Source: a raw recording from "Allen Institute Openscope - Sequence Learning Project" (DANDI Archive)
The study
Head-fixed mice on a running wheel passively watched three 2 s natural movie clips (A, B, C) while two-photon microscopy imaged four visual cortical areas at two depths. Random-order sessions came before and after training with repeated A-B-C. The project asks whether neurons come to predict a learned sequence, and whether this is common to several areas.

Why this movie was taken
It samples the random-order block after 500 A-B-C repeats (one earlier training session), about 65 min in. Awake female Cux2-CreERT2;Camk2a-tTA;Ai93 mouse 688425, P146; anteromedial visual cortex (AM), 175 µm deep. GCaMP6f in upper-layer excitatory neurons brightens with firing. Left: fluorescence. Right: dF/F against each pixel's clip median, 0 to +147%; flickering speckle is noise. 142 frames, 0-59.32 s, about 0.42 s apart, each averaging 4 raw frames; motion-corrected, smoothed; 1.19 µm pixels. Single spikes and fast onsets are not resolved; a steadily active cell looks dark at right. Onsets (s): A -1.3, 6.7, 8.7, 20.8, 32.8, 38.8; B 0.7, 12.7, 18.8, 24.8, 54.8, 56.8; C 14.7, 16.8, 28.8, 36.8, 42.8, 44.8, 46.8, 50.8, 52.8; grey 2.7, 4.7, 10.7, 22.8, 26.8, 30.8, 34.8, 40.8, 48.8, 58.8. Running: 6-25 cm/s until about 18 s, then 0-2.

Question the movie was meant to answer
Which cells change brightness, when, and does this relate to clips, grey screen or running?

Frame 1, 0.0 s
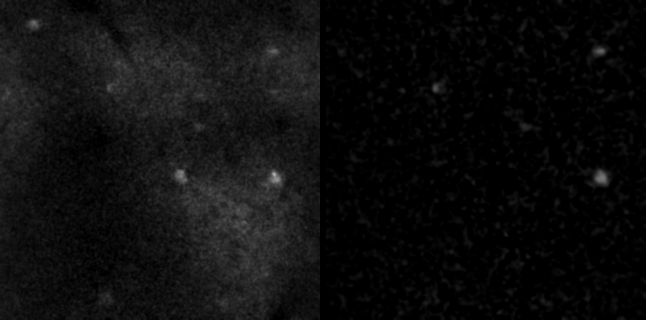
We are looking into layer 2/3 of AM, a higher visual area that receives input from primary visual cortex and, in other mouse work, also carries signals related to running and arousal. Excitatory neurons here fire sparsely. Each spike burst admits calcium through voltage-gated channels, and GCaMP6f binds it and brightens, then fades over several hundred milliseconds as calcium is cleared. The somata sit in a diffuse glow of labelled dendrites and axons, crossed near the top by a dark streak, probably a blood vessel's shadow. The random clip order tests whether one session of A-B-C training has left cells that respond to, or anticipate, particular clips.

The mouse is now running, 1.3 s into clip A, and only a few neurons are above their own clip medians. The strongest lies by the right margin, with a second above it near the upper right corner; a third beside the vessel-like streak and a faint one right of centre are weaker. The bright cells near the centre and in the upper left corner are almost absent from dF/F, so they are near their usual level, whether from steady firing or high resting fluorescence. One frame cannot separate responses to A from running-related or spontaneous activity; repeats of A, especially after running stops, will help.

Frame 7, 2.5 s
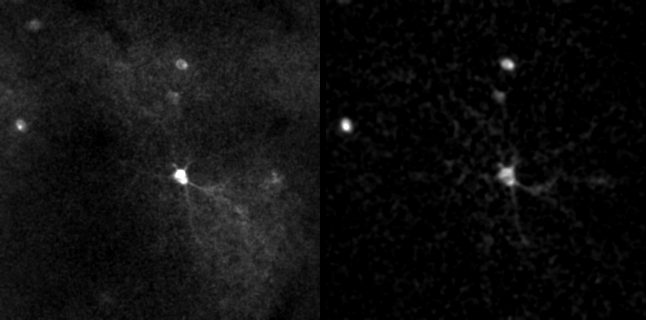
Different neurons now carry the activity as clip A gives way to B at 0.7 s. The right-margin cell fades over about two seconds, longer than a single GCaMP6f transient should last, so its firing probably tapered off across the change of clip. A low left-margin cell brightens first, weakly, 0.6-1.0 s into B, and is dark by 2.1 s. About 1 s into B, a second left-margin cell just above it and one above the centre begin to brighten together; both are strong by 2.1 s and still bright now. The cell above the centre appears as a ring because the indicator is largely excluded from its nucleus.

Just before B ends, the central neuron brightens within one frame and its branching dendrites light up with the soma. This suggests a burst whose spikes back-propagate and open dendritic calcium channels, though synaptic input could contribute. Its dF/F is lower than its raw brightness suggests because its baseline is high. Features at successive points in B could drive all of these cells, but running or chance remains possible until B repeats.

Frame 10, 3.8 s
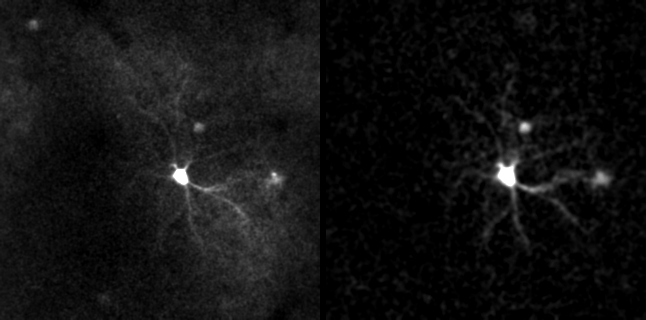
The active group changes again as B gives way to grey at 2.7 s. The left-margin cell drops sharply by 2.9 s and the upper ring cell fades to near its median by 3.4-3.8 s, as expected if firing stopped around the end of the clip and calcium was then cleared. Both remain candidates for late-B responses.

The central neuron does the opposite. Its dendritic signal nearly vanishes at 2.9 s, then a second, larger event builds through 3.4 s to 3.8 s, when branches on all sides of the soma light up. Such arbor-wide calcium suggests stronger burst firing invading the dendrites. Firing this strongly in grey weakens the idea that B's features alone drive it. The rise also looks late for a simple clip-offset response, so running, arousal or spontaneous input is at least as plausible.

A small soma just above and right of it also brightens at 3.8 s, 1.1 s into grey. So does the right-hand cell, the same one that was strongest in the opening frame, so its activity is not tied to clip A. Shared input could link them, though one coincidence cannot show that.

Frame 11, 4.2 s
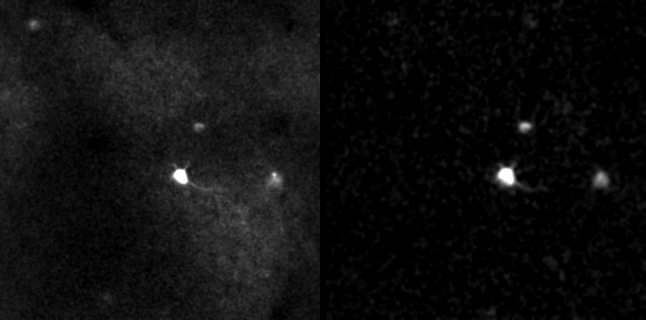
The central neuron's burst has probably ended or weakened, and calcium is clearing from its dendrites before its soma. Within one frame the arbor loses nearly all its signal, leaving short stubs at the soma and the first stretch of the thick branch toward the right, while the soma stays at the top of the display range, hiding any modest decline. Thin processes have more membrane per volume, so pumps and exchangers typically empty them faster; continued firing too weak to fill the distal branches would look similar. A slight focus shift in this running mouse could exaggerate the loss.

The small soma above and the cell right of centre dim only slightly. The right-hand cell outlasts the branch that reached toward it, so its signal is its own rather than that dendrite's spillover. All three remain active 1.5 s into grey without a new stimulus, which fits running, arousal or spontaneous drive, though a slow offset response is not excluded.

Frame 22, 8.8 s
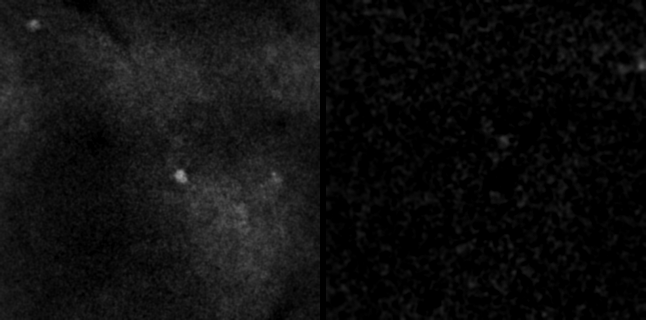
The burst in grey dies away cell by cell, and then clip A brings back a cell that was active in the opening A. The right-hand cell is near its median by 5.5 s and the central neuron by 6.7 s, as A begins. The small soma above instead peaks at 5.0-5.5 s, just into a second grey, and fades by about 7.6 s, so it must have fired again after the central burst ended. That weakens the idea of one shared input. The mouse keeps running throughout, so running alone does not hold these cells active, though changes in speed or arousal could matter.

About 0.4 s into A (7.2 s), a soma between the central neuron and the small one brightens along with a spot at the extreme left edge. Neither belongs to the B pair: they lie about 90 and 40 µm from the ring and left-margin cells, which stay dark in A.

At 7.6 s, 0.9 s into A, the cell near the upper right corner that was active in the opening A returns, and its neighbour follows at 8.4 s, 1.7 s into A. The strong right-margin activity is not reproduced. The two upper-right cells are therefore the first candidates for A responses, at successive points in the clip. The next A has just begun, too recently to judge.

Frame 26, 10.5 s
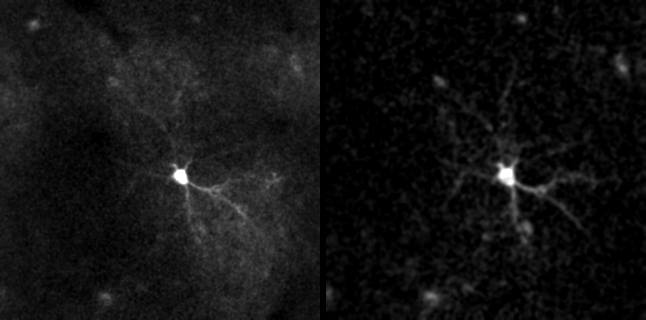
Clip A recruits the two upper-right cells again in the same order, and late in the clip the central neuron fires another strong burst. The first upper-right cell peaks at 9.7 s, 1.0 s into A, and fades as its neighbour rises to a peak at 10.5 s, 1.8 s in. The previous A gave 0.9 and 1.7 s, so each cell probably follows its own moment in the clip.

The central soma starts to brighten at 10.1 s with faint signal in nearby dendrites. One frame later the soma and branches on every side are bright, as expected if a burst drove calcium through the arbor. At 10.1 s dF/F shows almost nothing at the soma, probably because repeated activity has raised that cell's median.

Several other cells join at 10.5 s: one near the top, one beside the vessel-like streak, one toward the bottom, and a small spot just below the central neuron.

The burst comes 1.8 s into A, about the same delay as the cell's late-B event. Yet at 8.8 s, just after the preceding A, it was quiet. A's content alone therefore does not trigger it; a brief change in arousal or shared network input fits better, but is unproven.

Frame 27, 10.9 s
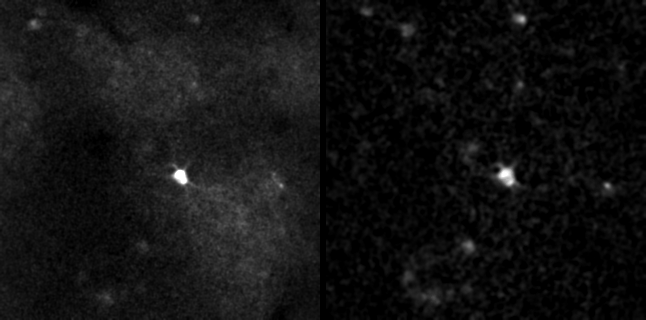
The central neuron's soma is still loaded with calcium just after clip A gives way to grey at 10.7 s, but its arbor has gone dark within one frame, leaving only short stubs. This repeats the 4.2 s pattern and fits the end of a burst, with thin branches emptying first. The cell beside the vessel-like streak, the upper-right late-A cell, the spot below the central neuron and the bottom cell all dim to between about a third and a half of their level in the same frame. Ordinary GCaMP6f clearance over 0.4 s can explain falls of that size, and for the upper-right cell they coincide with the end of A. New spots also appear near the vessel, left of and below the soma, and toward the right. With the mouse running, a slight focus shift could contribute to so many changes at once, but the resting somata and vessel keep their place, so it is not required.

The cell near the top brightens further and is the clearest candidate for continued firing. With grey only 0.2 s old, none of these changes can be assigned to clip offset.

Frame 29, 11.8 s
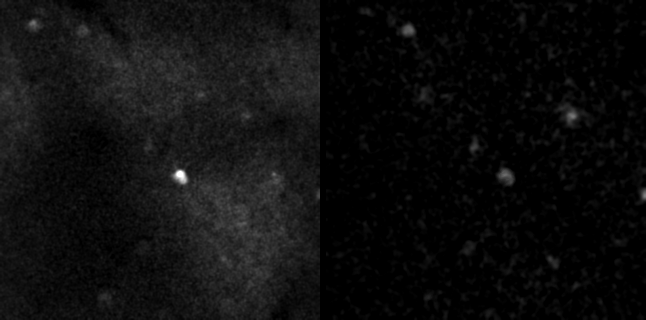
The central neuron is recovering from its burst: its soma dims over two successive frames and its dendritic stubs disappear, as expected when firing stops or slows and calcium is pumped out. This graded decline supports a real end to the burst, even if a focus shift exaggerated the loss of dendritic signal. The cell near the top fades at 11.4 s and is gone by 11.8 s, and the one below and left of the central neuron follows, so neither kept firing long into grey.

Other cells become active meanwhile. The soma near the vessel-like streak peaks at 11.4 s, while one in the upper right builds through 11.8 s. The small cell above and left of the central neuron brightens only briefly, to about +60%. A cell at the very edge of the right margin appears at 11.4 s and persists. It lies more than 50 µm from the right-hand cell active in the first A, which stays dark, so this is a different neuron.

These rises, 0.7-1.1 s into grey, could be offset responses, but staggered spontaneous or running-related activity is equally plausible.

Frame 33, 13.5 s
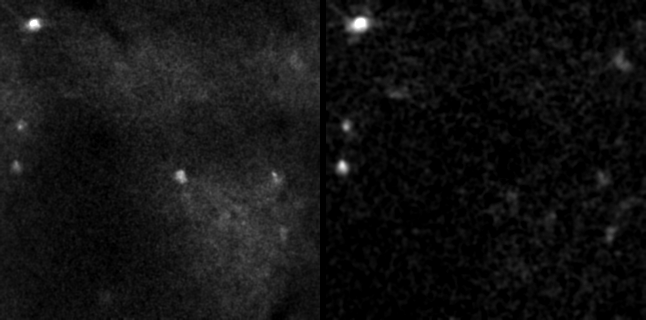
Two further neurons fire dendrite-filling bursts around the change from grey to clip B at 12.7 s, as the central neuron settles to its median. At 12.6 s the right-hand cell and the upper-left cell brighten with their branches. The right-hand cell loses its dendritic signal by 13.0 s and its soma dims through 13.5 s, a brief burst followed by calcium clearance. The upper-left soma climbs to its peak at 13.0 s with its arbor still filled, so it fired longer, and by 13.5 s it stays bright without its arbor. Both rises begin too close to B's onset to be called visual responses. Anticipation is possible but untested, and running-related or spontaneous drive is equally plausible.

At 13.5 s, 0.8 s into B, two left-margin cells light up at the same places as the two left-margin cells of the first B. The lower one is again ahead, at about +107% against +67%, as it was at 1.3-1.7 s. The ring cell is not yet active. A repeated order at a similar delay is what tuning to successive moments of B would produce.

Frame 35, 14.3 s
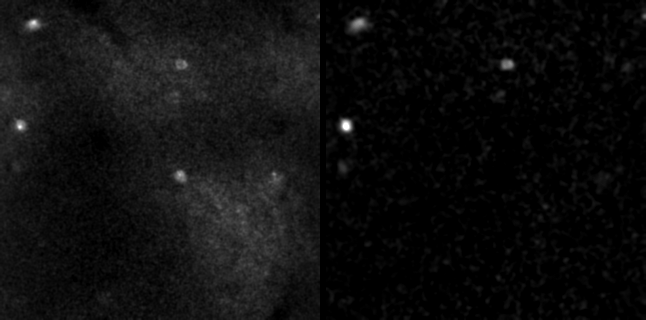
Clip B now drives activity in what look like the same neurons as in its first showing, clear evidence of repeatable visual tuning. The lower left-margin cell peaked first, at 13.5 s, and is now fading. The upper left-margin cell is strong by 13.9 s, about 1.2 s into B, and stays bright. The ring-shaped soma above the central neuron appears at 13.9 s and strengthens now, so its return is only slightly late. In the first B the lower cell was active 0.6-1.0 s into the clip and this pair at 1.4-1.8 s, suggesting that different moments of B excite different cells. That showing followed A and this one followed grey, so a preceding A is not required. A faint soma just below the ring cell also begins to brighten, as it did late in the first B.

The upper-left soma loses calcium after its burst. The central neuron stays near its median, so general arousal is a weaker explanation for the B cells. Both B showings came during running, however, so showings at rest are needed to separate the two.

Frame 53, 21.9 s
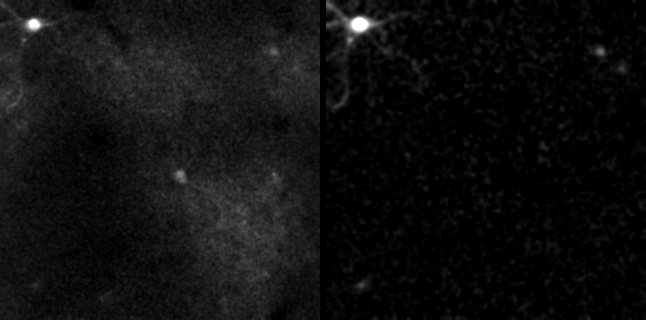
Clip-locked groups come up in turn as C, B and A play. In both consecutive Cs, a soma below and right of the ring cell peaks 0.4 s in (15.1, 17.2 s), and one below and right of the central neuron peaks late in each (16.8, 18.5 s), so both are candidate C cells. The bottom cell and the soma above and left of the central neuron also fire in both Cs, but each has fired outside C. Converging dendrites in the upper right corner light up at 17.2-17.7 s, in C.

The third B (18.8 s), with the mouse nearly still, recruits the lower left-margin cell weakly (19.4 s), then the left-margin cell strongly (20.2 s), then the ring cell and the soma beneath it weakly (20.6 s). The order is kept, so neither running nor a fixed preceding clip is required, though running may affect response strength. The central neuron brightens with its proximal dendrites 0.6 s into B.

Now, 1.1 s into A, the first upper-right cell has peaked at 0.7 s (+55%) and its neighbour is rising, as in the earlier As. The upper-left neuron fires its strongest burst yet, filling long dendrites. It was not seen doing this in earlier As, which suggests spontaneous or state-dependent drive.

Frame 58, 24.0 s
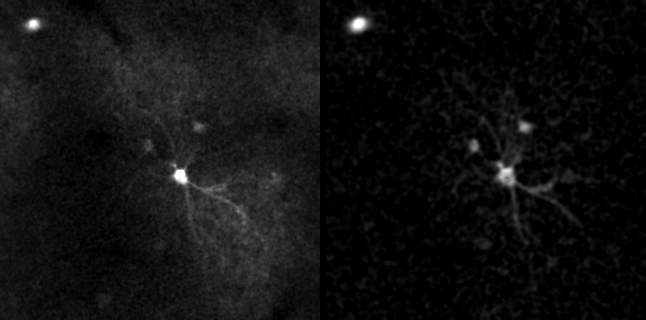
The two strongest neurons hand over activity as clip A gives way to grey at 22.8 s, with the mouse almost still. The upper-left neuron keeps its arbor filled through 22.3 s, then loses nearly all dendritic signal by 22.7 s, while its soma stays bright through 24.0 s. No wholesale exchange of structures accompanies this, so faster calcium clearance from thin branches is convincing here. The lingering somatic signal suggests a very large calcium load or continued weaker firing.

In grey, the soma above and left of the central neuron rises from 23.1 s, peaks at 23.6 s and is already dimming; it also fired in grey at 11.4 s, so it is not a C cell. At 24.0 s the central neuron fires an arbor-wide burst within one frame, together with the small soma above and right of it. The same two cells fired together at 3.8 s, 1.1 s into grey against 1.2 s here, so running is not required, and a delayed grey or offset input to both is possible. The grey from 10.7 s brought no matching new burst in either, so the drive is not fully reliable and spontaneous firing remains an alternative.

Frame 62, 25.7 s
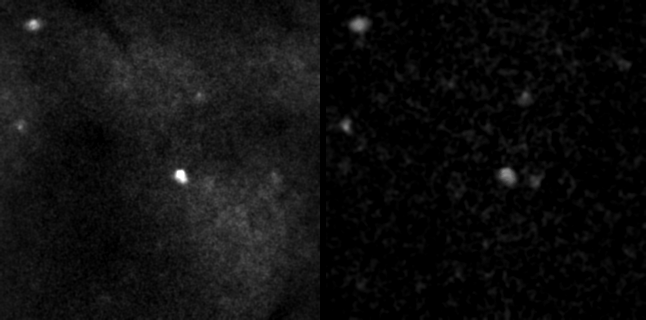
Clip B starts at 24.8 s, and about 0.9 s in, the left-margin cell brightens again, to about +50%, with only a trace at the lower left-margin cell. This fourth showing is the second with the mouse nearly still, so running is not needed for the left-margin cell to respond, though it is weaker than before. A soma above the centre brightens with it, but lies about 45 µm from the ring cell and is a different neuron; the ring cell itself is still silent at this point.

The central neuron's burst ran its course in grey. Its dendrites filled first, its soma peaked a frame later at 24.4 s, and by 24.8 s only short stubs remained beside a still-bright soma, which has dimmed since. Thin branches probably load and empty faster because of their high surface-to-volume ratio. The loss was nearly complete as B began, so B is unlikely to have ended the burst.

Two smaller somata above it fade separately, the right one by 24.8 s and the left one by 25.2 s. The upper-left soma dims slowly, as expected after heavy calcium loading or with waning firing.

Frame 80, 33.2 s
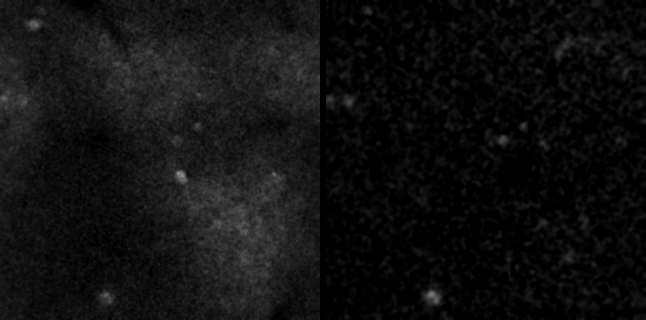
Small groups tied to grey, C and A follow one another with the mouse nearly still. The left-margin cell fades by 26.9 s and the ring cell gave at most a trace, so this fourth B response was weak. Converging dendrites at the upper right corner light up at 26.9 s and again at 31.6-32.0 s, both in grey, but they also did so in C at 17.2-17.7 s. Their soma is probably outside the view, so this is likely one neuron firing repeated bursts.

About 1 s into grey (27.3-27.8 s), the central neuron fires a smaller event, and the somata above it on the left and right brighten with it. The small right-hand soma fires still more strongly 1.2 s into the next grey (32.0 s), when the central neuron is silent. It has now fired about 1 s into several greys, so a delayed grey or offset response looks likely for it.

In C, the soma below and right of the ring cell returns at 0.6 s, and one below and right of the central neuron reaches +110% at 1.1 s. The bottom cell and the soma above and left of centre stay silent in C, so neither prefers it; the bottom cell rises just as A begins. At 33.2 s, 0.4 s into A, the soma between the central and small somata and the left-edge spot reappear, as in the A at 7.2 s.

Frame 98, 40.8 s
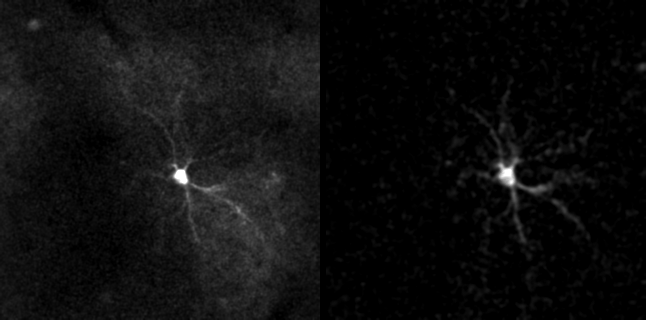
The central neuron fires another arbor-wide burst with the mouse nearly still, after A and C each recruited their own cells again. It stays near its median, including 0.7 s into A (39.5 s), then its soma and dendrites on every side fill with calcium at 40.8 s, right at the change from A to grey. That is too close to grey onset for an offset response. It resembles the 10.5 s burst late in A, but the cell was quiet 1.7 s into the previous A (34.5 s), so A does not drive it reliably. Internally generated or network-driven bursting fits best.

The first upper-right cell peaks at +58% 0.9 s into one A and +35% 0.7 s into the next; it has now answered every A, and no other clip, so its A preference is well supported. In C, the soma below the ring cell peaks at 0.6 s, the one below and right of the central neuron at 1.1 s (+73%), and a third weakly near the clip's end, the same order as in the previous C.

The small soma above and right of the central neuron rises 1.0 s into grey, peaks at 36.6 s before C starts, and is dark by 38.3 s. C did not start it, and the recurrence makes a delayed offset or grey response more plausible. The bottom cell's activity has faded by 34.5 s.

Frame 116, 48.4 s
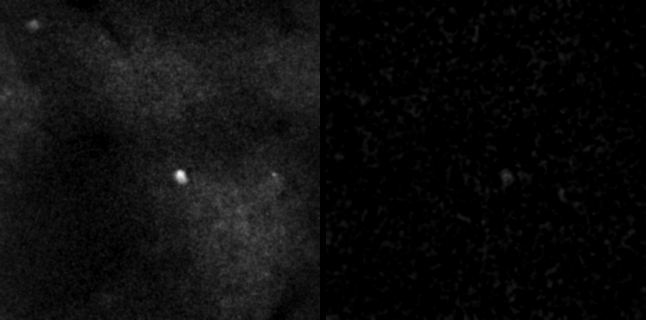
The central neuron fires a series of bursts through grey, and then its calcium clears over several seconds with the mouse nearly still. Its arbor empties at 41.2 s, fills again on every side at 41.7 s, empties once more, and refills at 42.9 s as C begins, with its soma near or at the top of the range from 41.7 to 44.6 s. These separate refillings show repeated bursts rather than one slow decay. By 44.6 s only the soma remains bright, and it falls to about +35% by 46.3 s. A smaller event at 46.7-47.1 s, with faint signal in nearby dendrites, starts right at the change from one C to the next and is nearly gone at 48.4 s.

The small soma above and right rises 0.9 s into grey, peaks with these bursts and fades during C. It has now been active in five consecutive greys, following A, B, C, A and A, so a delayed grey or offset response looks more likely.

The bottom cell is also brightest in this grey, at 41.7 s, and does not fire again in the three back-to-back Cs. The cells that followed C earlier respond weakly or not at all here: the one below and right of the central neuron gives +28% at 1.0 s in the first C only. Adaptation to repetition or lower gain could explain this.

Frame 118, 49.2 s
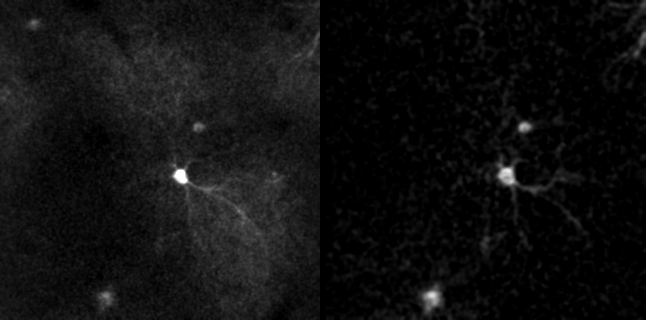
Several neurons fire together just after the third consecutive C gives way to grey at 48.8 s, with the mouse nearly still. All are quiet at grey onset; within one frame the central neuron fills its soma and mainly its right and lower branches, while the small soma above and right, the bottom cell and the converging dendrites in the upper right corner also light up. Steady landmarks, including the upper-left soma and the vessel-like streak, make a focus shift unlikely.

Such synchrony suggests shared input, either a visual offset signal or a brief network or arousal event. A rise within 0.4 s of grey fits an offset response, and each of these cells has been active in earlier greys, though the corner dendrites, the central neuron and the bottom cell have also fired in clips. The small soma has now joined six greys in a row, but usually appeared later, 0.5-1.2 s in, so its delay is not fixed. The central neuron has skipped some greys, so offset cannot be its only drive. Six seconds of C before the grey may have strengthened the response, but one case cannot show that.

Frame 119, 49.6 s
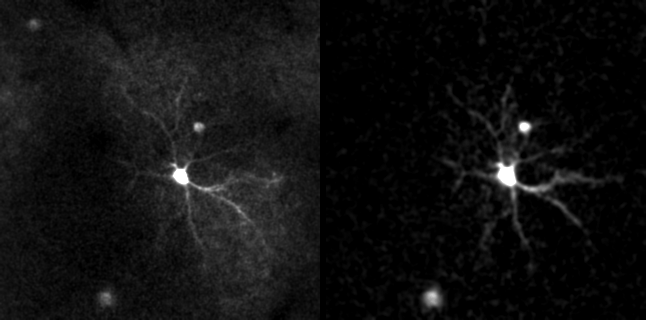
The central neuron keeps firing 0.8 s into grey, so its burst is outlasting the shared onset. GCaMP6f reaches its peak within about 0.1-0.2 s of a brief burst, so a further rise across this frame implies added spikes. The soma now saturates the display, and calcium fills branches above and to the left that were barely visible before, while the thick right-hand branch strengthens. Stronger bursting, with spikes back-propagating further, is the likeliest cause, though a slight focus shift could reveal some branches.

The small soma above and right also brightens, so it too probably fired again. The bottom cell roughly holds its level, and the dendrites in the upper right corner go dark, consistent with a briefer event. A shared trigger, whether clip offset or arousal, may therefore have started these cells together, with each cell's own inputs and excitability setting how long it fires.

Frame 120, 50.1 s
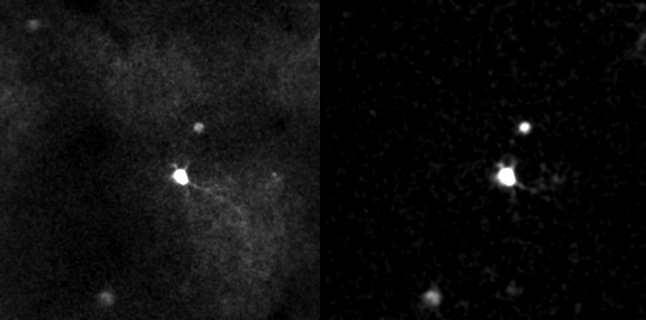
The central neuron's burst has probably ended or weakened sharply, because nearly its whole arbor loses calcium within one frame while its soma remains saturated. Only short stubs and the first stretch of the thick right-hand branch stay above baseline. The same order followed earlier bursts, as expected if thin, high-surface branches extrude calcium fastest. The small soma above, the bottom cell and the upper-left soma all keep their place and shape, so a focus shift is a weak explanation. Sparse firing that no longer fills the distal dendrites remains possible, since saturation hides any somatic decline.

The small soma stays strong and the bottom cell dims only modestly, so both hold calcium longer than those branches, though slow somatic clearance could explain this without new spikes. Faint signal returns at the upper right corner. At 1.3 s into grey, with C still 0.7 s away, this arbor-filling phase has ended without a new clip, consistent with a transient offset or arousal drive.

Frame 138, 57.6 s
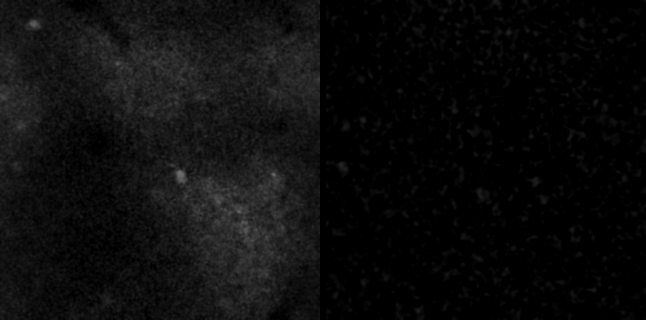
The local network falls quieter after the grey-period burst, and the clip cells respond weakly or not at all. The central neuron clears its calcium gradually during C: its soma is bright without dendrites at 51.3 s, weak by 52.6 s and near its median by 53.9 s, so firing has stopped or become very sparse. The small soma fades faster. The bottom cell fades too but fires again just after the second C begins (53.0 s). The cell below and right of the central neuron lights up to about +50% 1.1 s into that C and is dark by 54.3 s. It was active at about the same delay in the Cs at 29.9, 37.9 and 43.8 s and in no other clip, so it is probably tuned to that moment of C, with variable strength.

In B, the lower left-margin cell responds at 55.5 s, 0.7 s in, near its usual delay, and only faintly in the next B. The left-margin and ring cells are dark 1.6 s into B (56.4 s), when both were strong during running; 0.8 s into the next B the left-margin cell shows a trace and the ring cell nothing. The third B also followed two Cs yet evoked activity, so preceding clips do not explain the loss. Lower arousal, adaptation or response variability could. B tuning is thus repeatable in timing but variable in strength.

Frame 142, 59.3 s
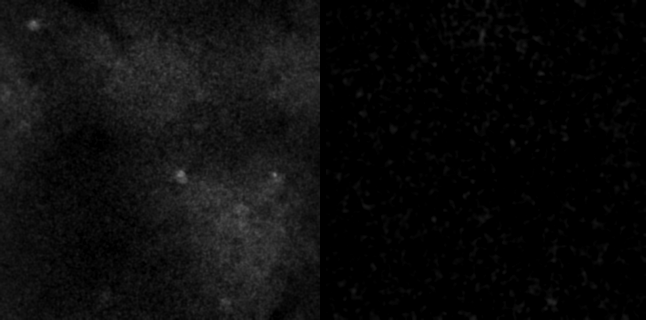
A few neurons fire briefly around the change from B to grey at 58.8 s, while the rest of the local network stays quiet and the mouse is nearly still. The left-margin B cell rises slightly, by about 10%, from 57.6 to 58.5 s, a very weak response in the last B. At 58.9 s a compact spot appears beside it, and a soma near the lower margin, well to the right of the bottom cell, brightens, with a faint signal to the left of the central neuron. By 59.3 s only a trace of the lower soma remains, so each probably fired just a few spikes. Only 0.1 s into grey is too early for a convincing offset response. The spot is smaller than the left-margin soma and about 7 µm off its centre, so it may be a neighbouring process. The ring cell remains silent.

The central neuron and small soma show no response 0.5 s into grey, unlike the group at 49.2 s. Offset therefore does not reliably recruit them this early, though the small soma often fires later. State-dependent or internal drive fits the central neuron best. B tuning in the left-margin and ring cells has weakened, and this clip shows no learned prediction.

